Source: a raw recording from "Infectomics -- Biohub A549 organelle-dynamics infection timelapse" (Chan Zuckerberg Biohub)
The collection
Live A549 human lung adenocarcinoma cells carrying fluorescent reporters were filmed on Mantis, a combined label-free and light-sheet microscope, to follow organelle dynamics with and without flavivirus. With this marker there are 30 Zika fields (five wells) and 6 uninfected fields (well D6). Nobody chose this field for what it shows, and it may be uneventful. Fields of one well can overlap, so they are not independent replicates.
This movie: Zika virus, MOI 5. Left panel: fluorescence, green = G3BP1 (cytosolic; gathers in stress granules), magenta = pAL17, a viral infection reporter. The record does not explain how pAL17 works; from general knowledge, such sensors are anchored in the endoplasmic reticulum and move into the nucleus once cut by the viral protease. Right panel: label-free phase of the same field, one plane. 55 frames, 30 min apart, about 3 to 30 h after infection (taking the archive's 'hours post perturbation' as the first frame); 0.227 µm per pixel. Fluorescence is a projection that may not span the full cell depth, with gamma 0.7 and fixed contrast; the brightest parts can saturate. Bleaching, drift and focus are uncorrected.

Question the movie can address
How do the distributions of G3BP1 and the infection reporter, and the shape and condition of the cells, behave over time after Zika virus is added, and do cells differ?

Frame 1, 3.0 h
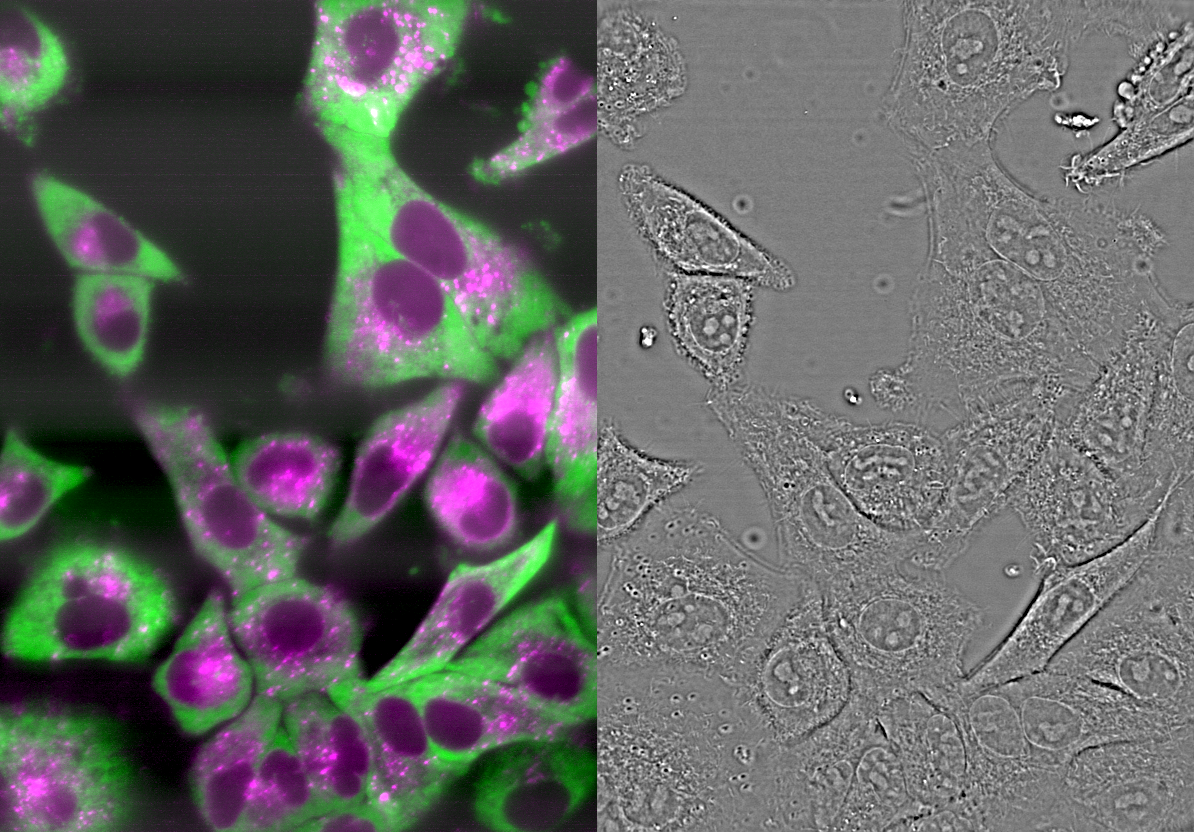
These A549 lung carcinoma cells are at the quiet, early stage of a Zika infection, with no visible stress response yet. G3BP1 is an RNA-binding protein that normally stays dissolved in the cytosol. When translation initiation stalls, it condenses with untranslated mRNAs into stress granules, and work on flaviviruses shows that they often suppress this step. Here G3BP1 fills the cytoplasm smoothly and is excluded from nuclei, with no granules evident, so translation is probably not broadly arrested.

Zika replicates on remodelled ER membranes, where its protease cuts the viral polyprotein. If pAL17 is an ER-anchored protease sensor, cleavage should move its signal into the nucleus. For now pAL17 lies mostly beside and around nuclei, in a haze and bright puncta; the puncta may be reporter in lysosomes or aggregates. Nuclei are dimmer, and their weak signal could be baseline or out-of-focus light, so I see no clear sign of cleavage. Reporter level already varies widely between cells, so each cell must be compared with itself.

Most cells are spread and attached, with intact nuclei and distinct nucleoli, though one at the upper right edge carries surface blebs. The movie can test whether reporter relocation, granule assembly and cell damage follow, and in which cells.

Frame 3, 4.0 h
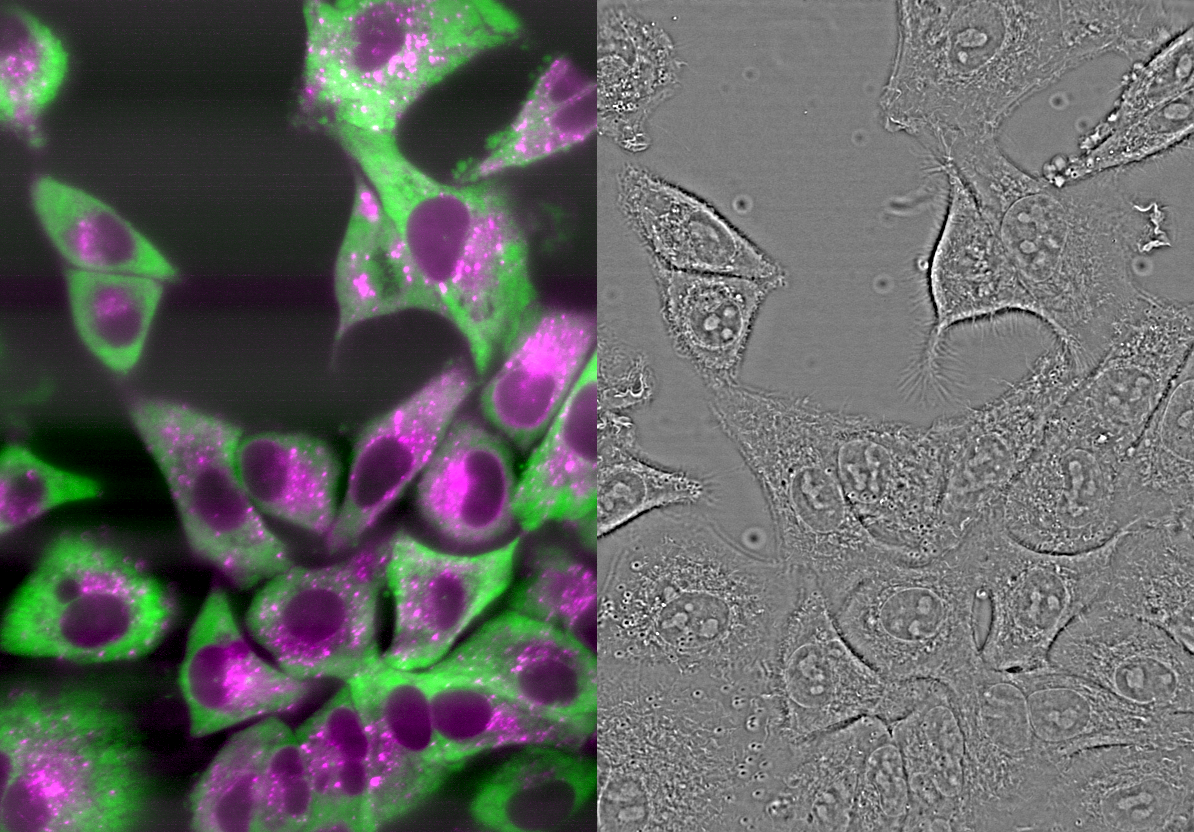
One cell of the large upper pair has probably entered mitosis. Through 3.5 h it was flat with a smooth oval nucleus, but by 4.0 h it has pulled its margins inward, leaving fine retraction fibres, and the nuclear outline is gone. G3BP1 now fills much of the former nuclear space except for a darker band, as expected if the nuclear envelope has broken down and condensed chromosomes exclude it. Bright pAL17 clusters flank the band, perhaps endosomes or lysosomes displaced by the spindle. This retraction alone is therefore not evidence of viral damage, although division has yet to be seen.

Elsewhere, the interphase cells still migrate and spread: a slender cell in the lower group broadens and fills much of the gap beside it. G3BP1 remains diffuse, without clear granules. Nuclei remain dim for pAL17, and several that had reporter lying over them now look clearer, supporting overlap rather than cleavage as the source of that signal.

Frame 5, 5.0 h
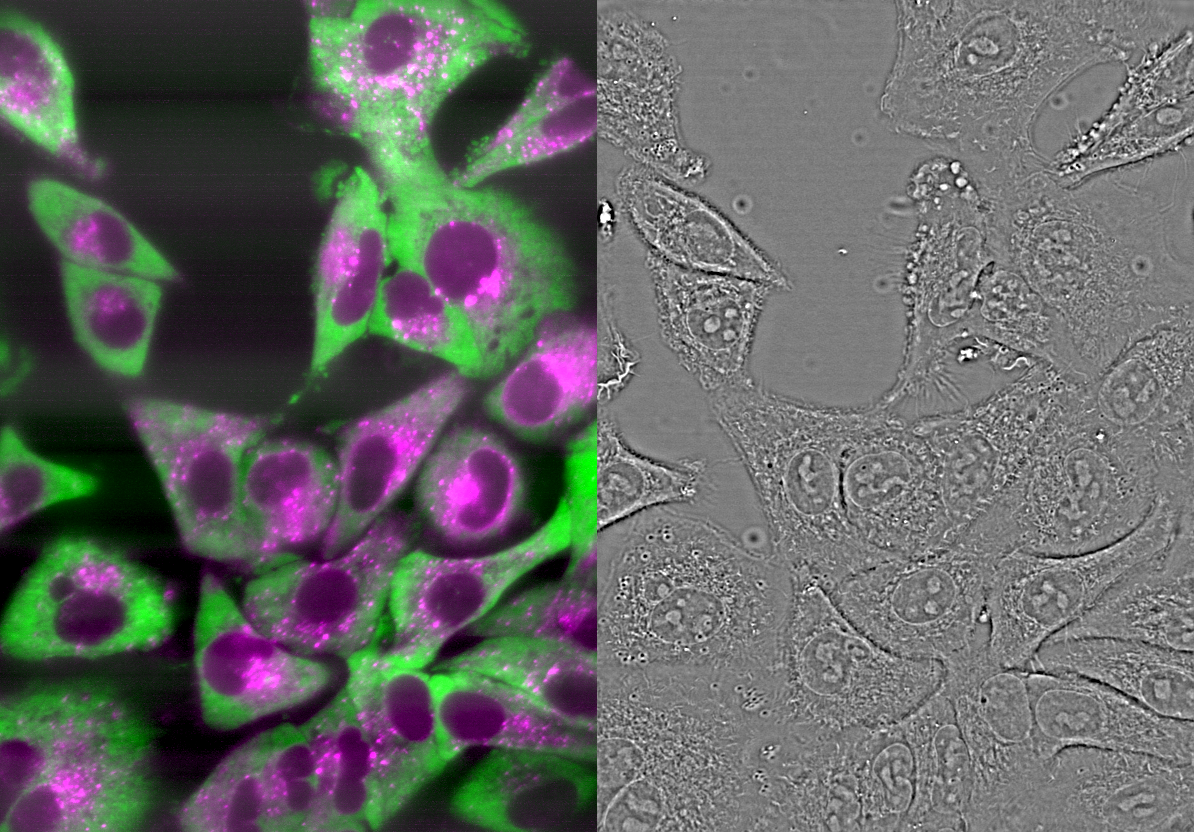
The retracted cell has completed mitosis, confirming that its rounding was division rather than viral injury. By 4.5 h two daughters with small nuclei stand on either side of the former division plane. By 5.0 h both nuclei are larger and strongly exclude G3BP1, showing that nuclear envelopes have re-formed and restored compartment boundaries as the chromatin decondenses. Each daughter inherited pAL17 puncta, now gathered beside its nucleus. The outer daughter carries G3BP1-containing blebs at one end; these are probably cortical blebbing during respreading, though early damage is possible. Zika exposure has therefore not blocked division in this cell, whose infection status is unknown.

In a rounded cell of the lower group, a dense pAL17 mass presses against or overlies a nucleus that has been kidney-shaped since 3.5 h. Zika replication vesicles and modified ER can gather on one side of the nucleus in A549 cells (PMC13288479), but uninfected cells of this dataset show the same dents beside pAL17 masses, so an ordinary Golgi–centrosome cluster is the likelier cause this early. A fine pAL17 rim there fits ER and nuclear envelope anchoring. Nuclei elsewhere remain dim, and G3BP1 forms no clear granules.

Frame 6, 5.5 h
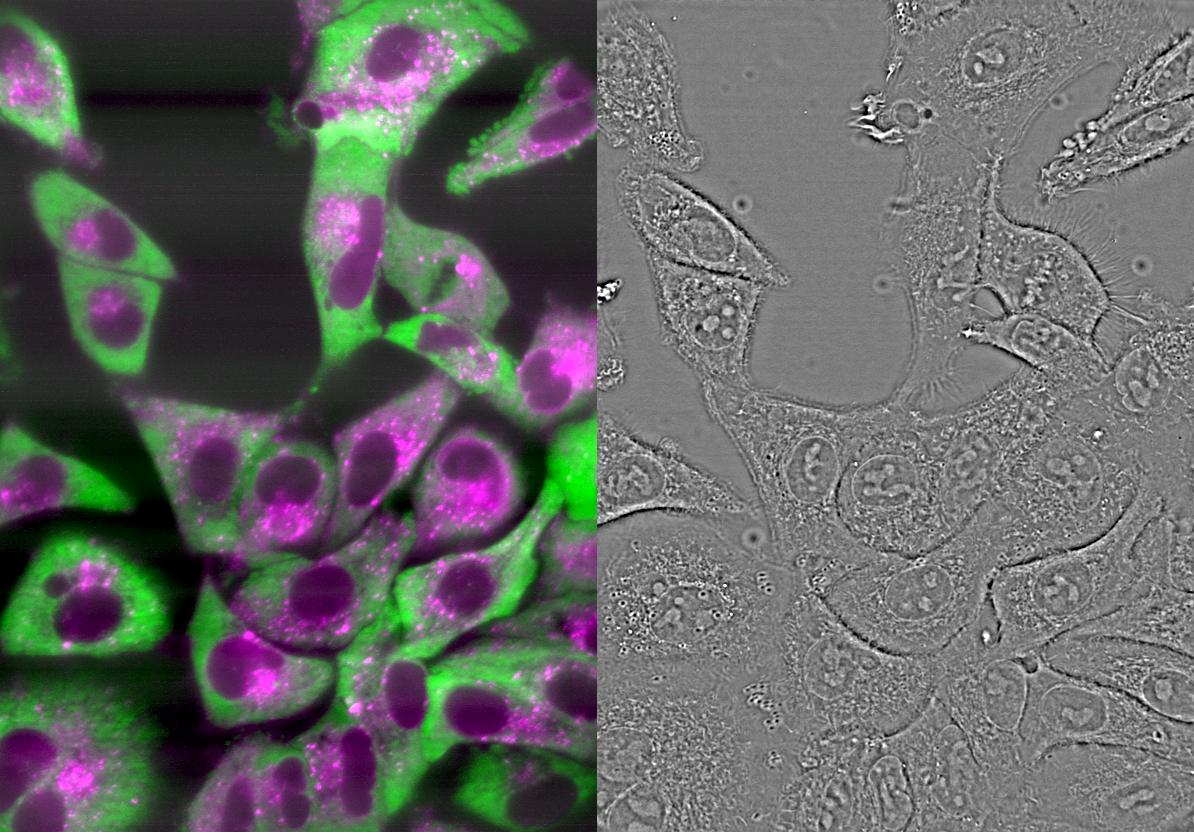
A second cell, the large neighbour of the new daughters, has now probably entered mitosis. Its big round nucleus, intact at 5.0 h, has lost its boundary: G3BP1 spreads through the former nuclear space except for a dark oblique band, as expected of condensed chromosomes at a metaphase-like plate. The cell has drawn in its margin, leaving retraction fibres, and its pAL17 cluster lies beside the band. Viral exposure has thus not stopped a second cell from entering division.

The outer daughter has lost its end blebs and spread upward to meet the cell above, so those blebs were more likely respreading than early damage. The inner daughter has stretched into a thin spindle shape, probably as the neighbour's retraction freed space.

In the rounded lower cell, the dense pAL17 mass has loosened and its nucleus has become rounder, while a neighbour's nucleus is now indented beside its own mass. Such dents are reversible, weakening a virus-specific reading. Interphase nuclei stay dim for pAL17, and G3BP1 remains granule-free.

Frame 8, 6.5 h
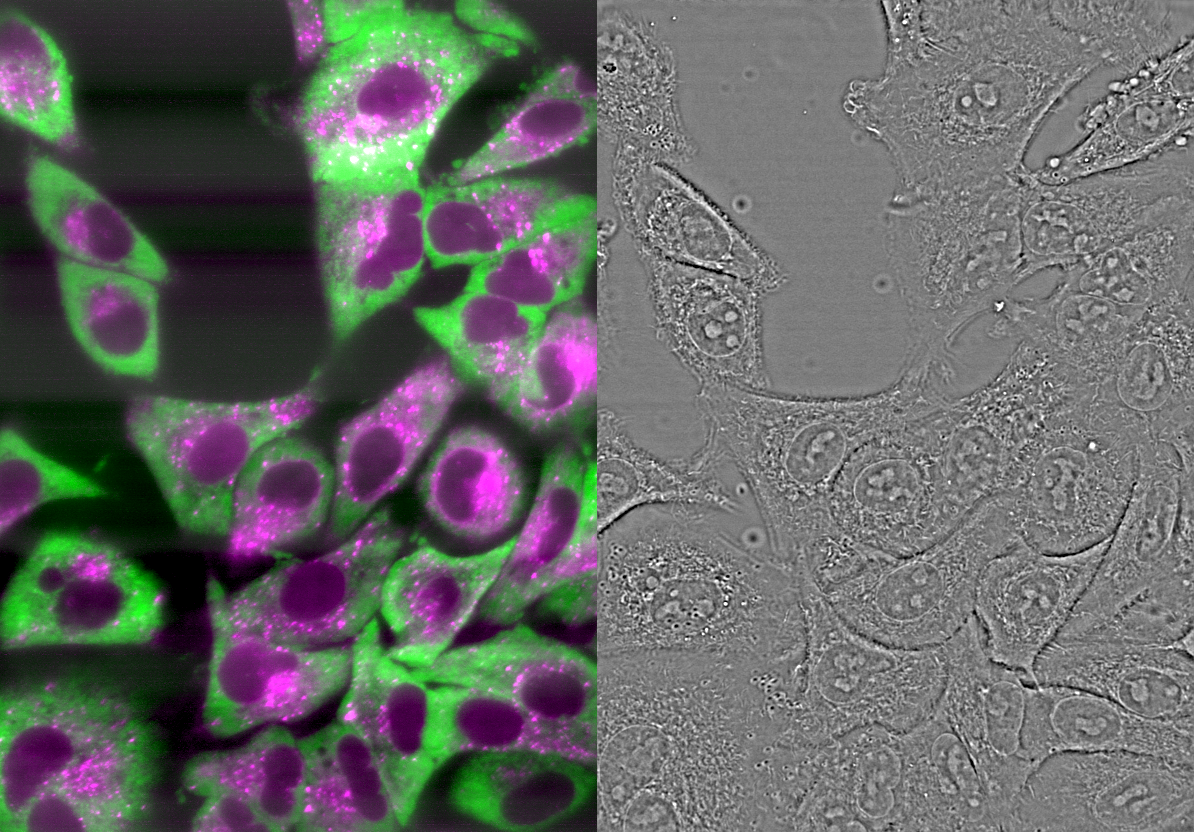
The second mitotic cell has completed division, so a second cell has finished mitosis during virus exposure, though its infection status is unknown. By 6.0 h two compact daughters exclude G3BP1 from small re-formed nuclei; by 6.5 h those nuclei have enlarged and the daughters have spread against their neighbours. pAL17 puncta are present in both daughters, largely clustered beside their nuclei.

The outer daughter of the first division has broadened, while its elongated nucleus has become lobed, with pAL17 clustered along one side. Uneven spreading forces or imperfect nuclear reassembly could cause this; it does not by itself indicate infection.

In the rounded cell of the lower group, a compact pAL17 mass still dents the nucleus but has shifted around it, with the dent following. This suggests a mobile perinuclear assembly pressing on the nucleus, possibly Golgi–centrosome or remodelled ER.

White spots in the upper cell are probably pAL17 puncta overlapping bright G3BP1, not stress granules. Most nuclei remain dimmer than perinuclear pAL17. The left-hand cell of the lower group is a possible exception: its smooth nuclear signal rises about 1.7-fold from 5.0 to 6.5 h, drawing level with its cytoplasm, while the nucleus of its right-hand neighbour stays dark. This may be the first reporter release, though a change in nuclear height could mimic it.

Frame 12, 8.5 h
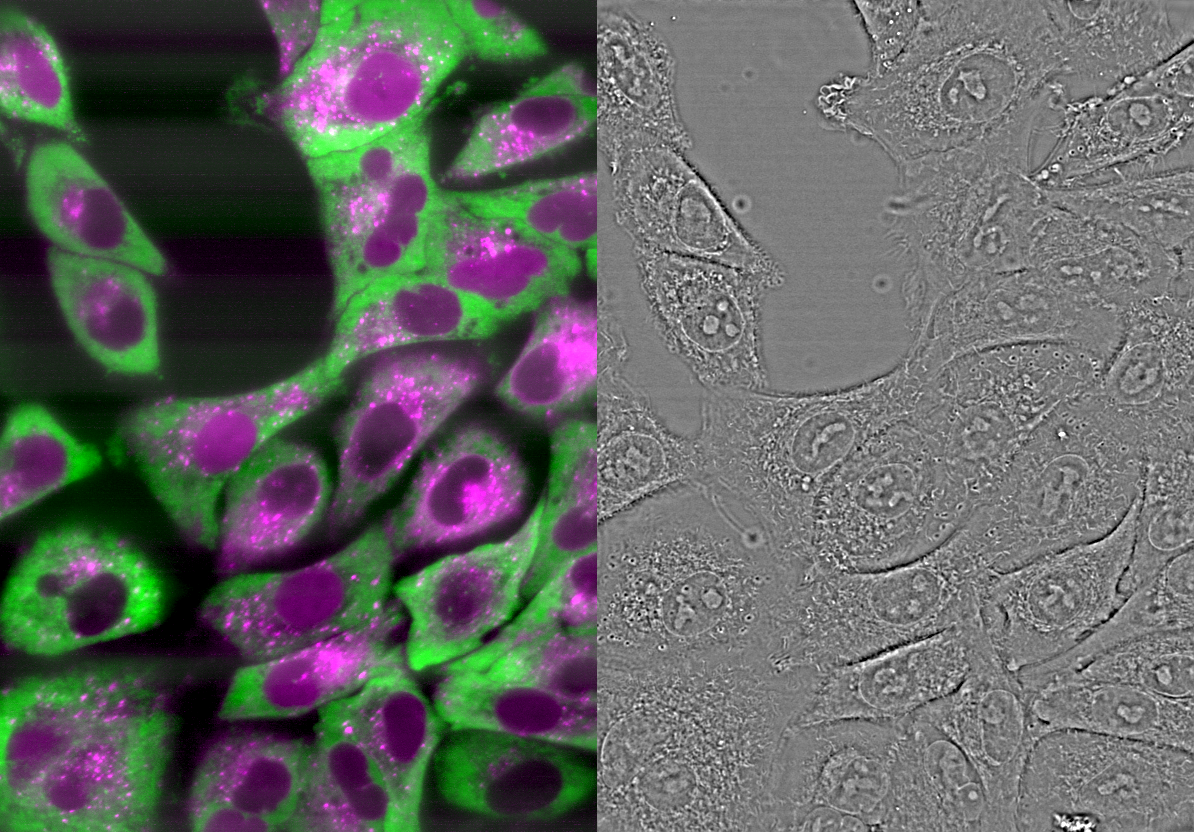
The reporter is now entering nuclei, and only in some cells. In the left-hand cell of the lower group, whose nucleus was already level with its cytoplasm by 6.5 h, smooth nuclear pAL17 climbs by roughly another third to 8.5 h as the cytoplasmic signal falls. The large upper cell, the lens-shaped cell lower in the group, one cell in the recently divided cluster and an edge cell at upper left brighten too. Neighbours rich in perinuclear pAL17 keep dark nuclei, so field-wide brightening is unlikely. If pAL17 is a protease sensor, this would be early cleavage and staggered infection; changing nuclear height or overlying signal could still contribute.

The outer daughter of the first division has divided its nucleus into deep lobes, plus a small rounded body that appears separate from 7.5 h. This favours imperfect nuclear reassembly or chromosome missegregation over spreading forces alone.

The upper-right cell blebs heavily at 7.0 h, then largely recovers, so its blebbing was not terminal. Cells along the central gap extend and meet, closing it by 8.5 h. G3BP1 forms no clear stress granules, even where nuclei brighten.

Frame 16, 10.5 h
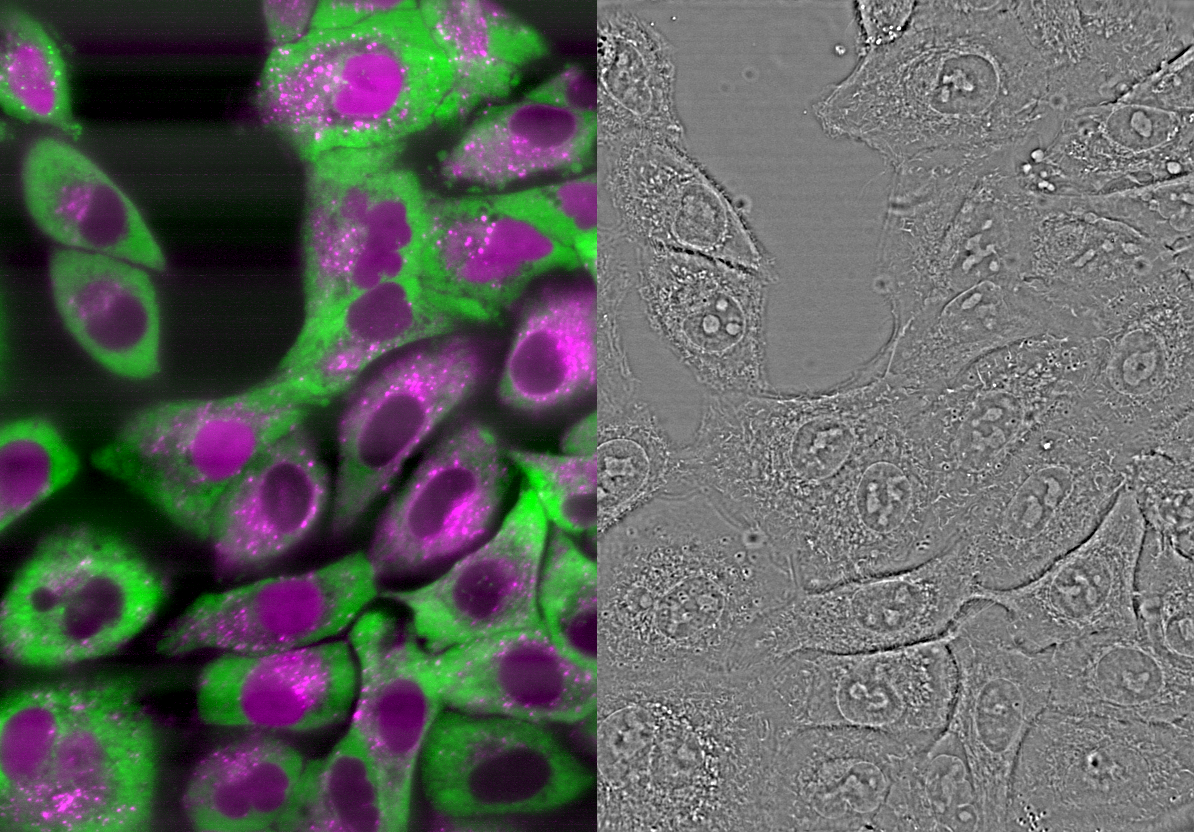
The first convincing G3BP1 condensates appear, in the upper-left edge cell whose nucleus has been gaining pAL17 since about 7.5 h. Its G3BP1 is smooth at 9.0 h; by 9.5 h bright granules crowd the cytoplasm around the nucleus, most without pAL17 puncta, and they are fewer and smaller by 10.5 h. They are probably stress granules: although Zika restrains their assembly (PMC6613768), ER-stress signalling phosphorylates eIF2α in a minority of Zika-infected A549 cells (PMC13288479). Other cells with bright nuclei keep G3BP1 diffuse.

The split between cells is widening: nuclear pAL17 is sustained in the left-hand cell of the lower group and climbs further in the large upper cell. The compact cell below the group joins them, its nucleus brightening from 8.5 to 10.5 h, although part of its perinuclear mass overlaps it. Neighbours rich in cytoplasmic pAL17 keep dark nuclei, so reporter abundance alone does not explain the signal. If pAL17 is a protease sensor, this fits viral protease activity starting at different times; differences in baseline reporter distribution remain possible.

At the right edge, a third cell probably divides: it is rounded without a clear nucleus at 9.5 h, and smaller cells occupy its place by 10.5 h. The formerly indented nucleus becomes smoothly oval as its pAL17 mass loosens. The daughter with the lobed nucleus stays spread, so that defect has not been acutely lethal.

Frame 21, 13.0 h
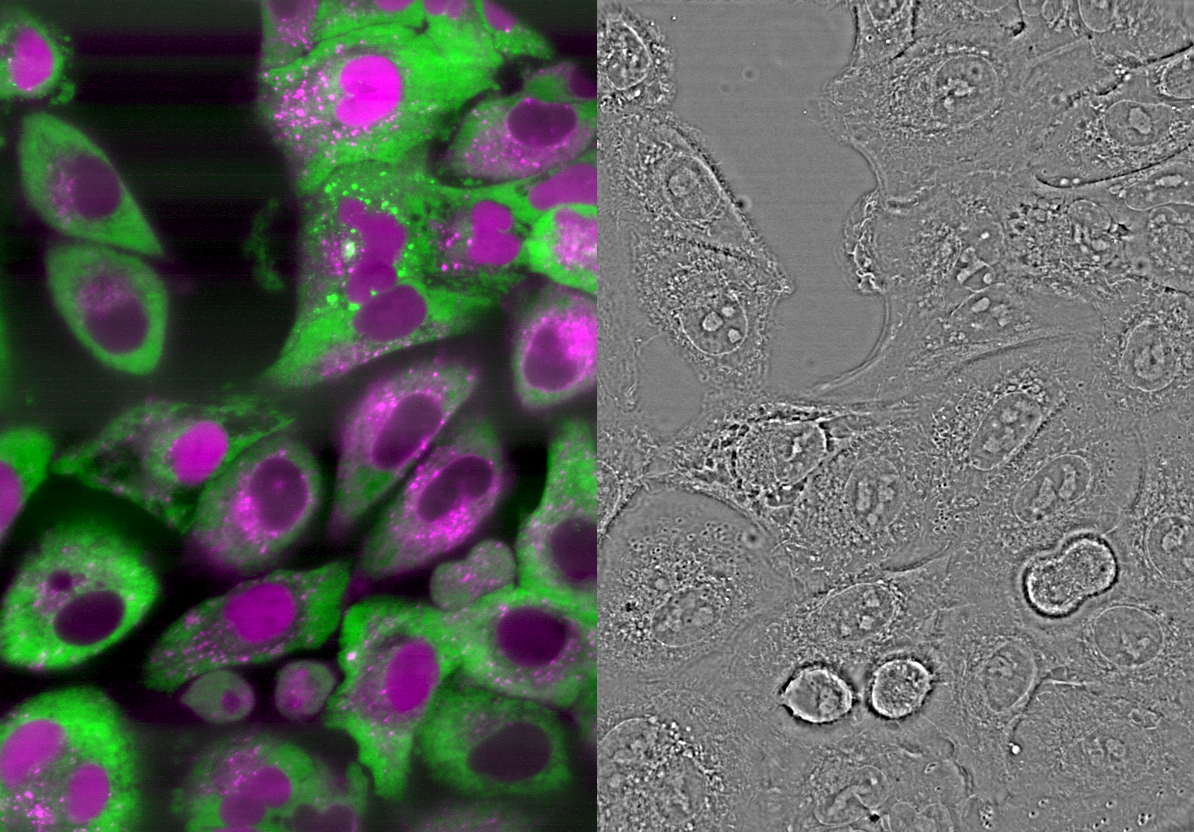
G3BP1 condensation reaches a second cell, the daughter with the lobed nucleus. It keeps G3BP1 diffuse through 12.0 h, then forms scattered granules at 12.5 h that are larger and brighter by 13.0 h. Most lack pAL17 puncta, so overlap does not explain them; they are probably stress granules, perhaps triggered by viral RNA sensing and a translation block. Its nuclear defect is another possible stress source. In the upper-left edge cell, which condensed G3BP1 first, granules dwindle and a cavity-filled zone opens beside the nucleus at 11.5–12.0 h, then refills by 13.0 h.

The left-hand cell of the lower group, long bright for nuclear pAL17, retracts from 12.0 h. Its G3BP1 becomes lacy around dark spaces and its phase texture coarsens, suggesting vacuolation and injury, without clear granules. Zika-induced ER swelling is plausible. The granule cell's right-hand neighbour also turns mottled.

The compact cell with the bright nucleus rounds at 12.5 h and splits into two by 13.0 h, while a triangular cell to its right rounds and furrows. If nuclear pAL17 marks protease activity, an infected cell can still divide. Several pAL17-rich neighbours keep dark nuclei and look healthy, so responses still differ between cells.

